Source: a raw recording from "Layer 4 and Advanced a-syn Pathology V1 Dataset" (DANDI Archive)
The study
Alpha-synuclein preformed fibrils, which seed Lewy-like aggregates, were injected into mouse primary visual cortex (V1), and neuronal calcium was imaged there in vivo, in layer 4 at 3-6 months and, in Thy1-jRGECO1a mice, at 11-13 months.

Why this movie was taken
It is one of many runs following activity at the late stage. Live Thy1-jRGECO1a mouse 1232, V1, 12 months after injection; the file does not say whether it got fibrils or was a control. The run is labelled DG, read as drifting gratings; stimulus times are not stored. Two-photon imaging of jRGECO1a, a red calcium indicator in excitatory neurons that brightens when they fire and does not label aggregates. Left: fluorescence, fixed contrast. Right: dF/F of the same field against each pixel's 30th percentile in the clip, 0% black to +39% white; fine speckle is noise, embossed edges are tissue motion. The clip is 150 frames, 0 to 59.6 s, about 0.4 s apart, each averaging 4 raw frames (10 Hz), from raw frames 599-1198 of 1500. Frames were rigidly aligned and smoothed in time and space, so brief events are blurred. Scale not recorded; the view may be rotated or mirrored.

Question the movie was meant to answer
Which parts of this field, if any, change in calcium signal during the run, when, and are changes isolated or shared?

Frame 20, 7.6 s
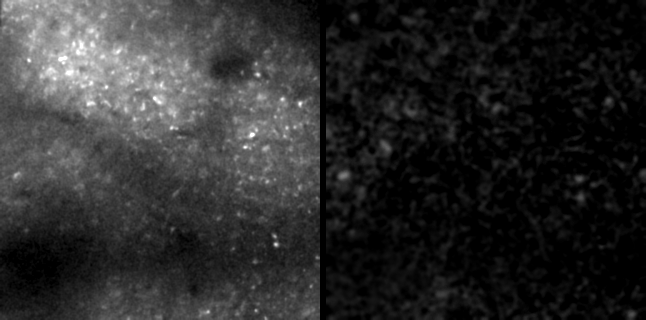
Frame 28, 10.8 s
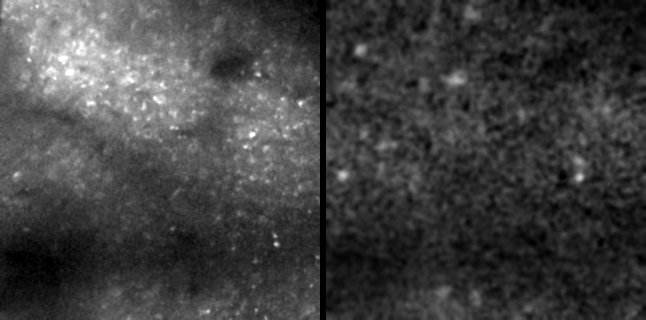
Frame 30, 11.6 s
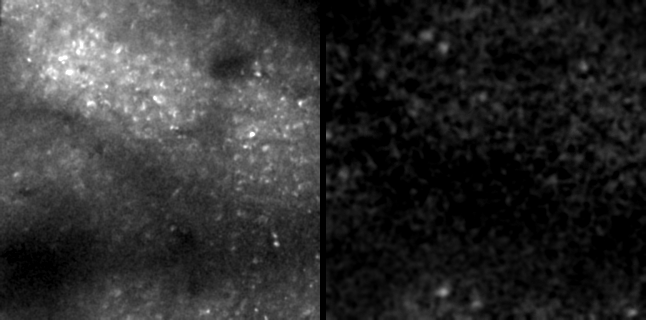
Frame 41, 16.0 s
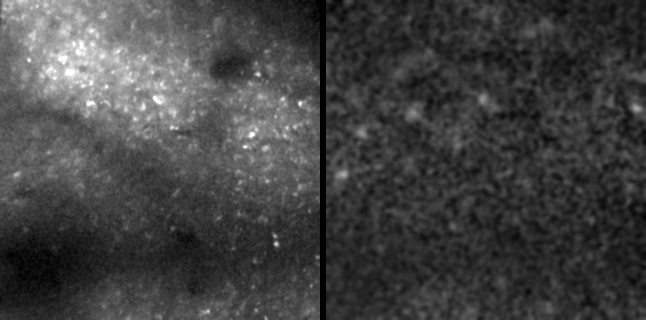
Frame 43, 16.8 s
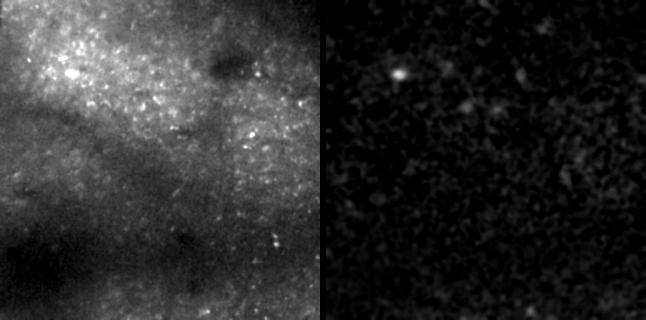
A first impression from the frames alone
A pair of neurons repeatedly stands out just after the shared lift collapses, like an OFF or late-phase response. Seen: two fixed positions are raised together at 4.8 s (one strong, one faint), 16.8 s and 21.2 s, each about 0.8 s after an even lift (4.0, 16.0, 20.4 s). One of them then gives the strong burst at 28.8-30.4 s, just after the 28.0 s lift. The notes treat several of these as unrelated independent bursts. Established: V1 contains cells that respond at stimulus offset. Inference: if the lifts mark the stimulus cycle, this pair could have a fixed late or OFF phase. Caution: any raised cell is easier to see once the background falls, and the pair dissociates at 29.6 s.

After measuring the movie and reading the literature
Two neurons keep time with a 4-second cycle
Two nerve cells in a mouse's visual cortex brighten at nearly the same moment of a 4-second cycle, probably the unrecorded stimulus schedule, just after the surrounding tissue peaks; whether this follows the stimulus switching on or off cannot be told.

What could not be done comes first: no stimulus log, no full-length recording, and the two cells could not be found again in this mouse's other runs (best patch match 0.43, no better than chance matches in other mice).

The first reader saw two neighbouring cells stand out just after the field dims and suspected a late or OFF response. The brightening is real. After subtracting a surrounding ring, the cells rise by roughly 8-18% at 4.8, 16.8 and 21.2 s, and one bursts alone to 30% at 29.6 s. Motion does not explain it.

The field signal carries a 4.0 s rhythm, also present in all five other movies; its phase from run start is similar in four of six. A stimulus schedule would do this, but that is inference. Part of the rhythm may be optical, since a vessel lumen also shows it (3.8%). On this clock the cells are reliable: their late score is positive in 14 and 15 of 15 cycles, the only two of 121 cells to reach 14, and in 7 of 7 later cycles not used to choose them. Five of 121 cells manage that last test, so it is uncommon, not unique. Among 300 spots between cells none matched them over the clip.

Three parts of the reading weaken. Aligned to the field's falls, as the reader framed it, held-out evidence is weak (p=0.058 and 0.28). They are not clearly a coupled pair: correlation falls from 0.30 to 0.12 without the common 4 s pattern. And 'OFF' is not shown. In another run from this mouse 116 of 266 somatic peaks fall 0.5-0.9 s after the 4 s boundary, near where these cells peak (0.6 and about 1.05 s), which suggests a common onset response. But only two of six movies show this clearly, and in this movie those phases are under-represented (24 of 216 peaks). So onset is favoured about two to one, no more.

The lag's size depends on analysis: about 0.9 and 0.5 s behind the ring without subtraction, longer with it, an effect described for mouse V1 (PMC5519560).

Grating-locked V1 cells in this indicator line are known (PMC6181368), as are OFF-preferring V1 cells (PMC9072422). Nothing here bears on alpha-synuclein, because the mouse's group is unknown. The practical by-product is the inferred 4 s schedule; the stimulus log would settle ON versus OFF.

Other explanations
1. OFF response: about 22% (part of the 72% above). For: both cells rise as the ring signal falls, and most cells here do not share the phase. Against: the phase matches the commonest one in 675 and 588.
2. Lag made or enlarged by neuropil over-subtraction: about 10% as the whole cause. A moves 0.60, 0.91, 1.15 s and B 0.25, 0.42, 0.68 s at weights 0, 0.5, 1. PMC5519560 reports delayed peaks at S=0.8. The raw lag of 0.9 s (A) and 0.5 s (B) remains.
3. The field rhythm is partly optical (stimulus light or gain), not neuropil: not excluded. 4 s modulation is 3.8% in a vessel lumen and 4.3% in the dimmest pixels against 2.7% in the brightest. Pure added light would be equal in raw units, but it rises from 21 to 68; pure gain would be equal in percent. Out-of-focus fluorescence also fits. This could distort the reference; as the cause of A and B, about 5%: non-cell spots do not show their late signal.
4. Internal rhythm or behaviour rather than stimulus: about 5%; matching phase from run start in 4 of 6 movies argues against.
5. Coupled pair: about 3%; little correlation remains after the 4 s mean is removed.
6. Chance selection: about 3%; contrast illusion alone: about 2%.
Slow indicator decay as whole cause: unlikely (half-decay 110-180 ms).

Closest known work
Nearest: PMC6181368 (opened in part). Thy1-jRGECO1a V1 cells responding to drifting gratings in 8 directions; half-decay 110-180 ms. Same indicator, area and stimulus type; differs in known stimulus times and no synuclein model. Left as new: only that these two cells trail the local ring, too little for a finding.
PMC5519560 (opened in part): neuropil strongly modulated by gratings in mouse V1 and more reliable than somata; over-correction delays peaks. Different indicators.
PMC9072422 (opened in part): OFF cells 55%, ON 27% in mouse V1; luminance receptive fields, not grating offset.
PMC4537103 (opened in part): long-delayed V1 reactivation after a brief grating flash; different stimulus.
PMC8643497 (opened in part): two-photon cortical imaging with striatally seeded alpha-synuclein; the passages read show no grating-phase analysis.

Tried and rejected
Alignment to field falls: weak held-out. Dropping A's big burst: phase stays at 1.03 s. Local neuropil timing: uniform around the pair, 3.6-3.9 s. Motion: none relevant. Repeating direction sequence: no repeat peak at 8 or 12 cycles, so tuning not recovered. Patch matching to other runs: no match. A looser test of locking that compared periods called 35 of 121 cells locked; replaced by cycle rotation, 18 of 121 at p<.01. Window shifts: A's 7 of 7 is unique to the original window; B also scores 7 of 7 one frame earlier.
Could processing have made it? Averaging 4 raw frames and smoothing cannot make a 4 s period, and clips start at different raw frames, yet 4 of 6 share a phase from run start; they do blur timing. The 30th-percentile baseline and 0% black clip exaggerate contrast in the right panel, so traces came from the left panel. The clip is 600 of 1500 raw frames, so 60% of the run is untested.

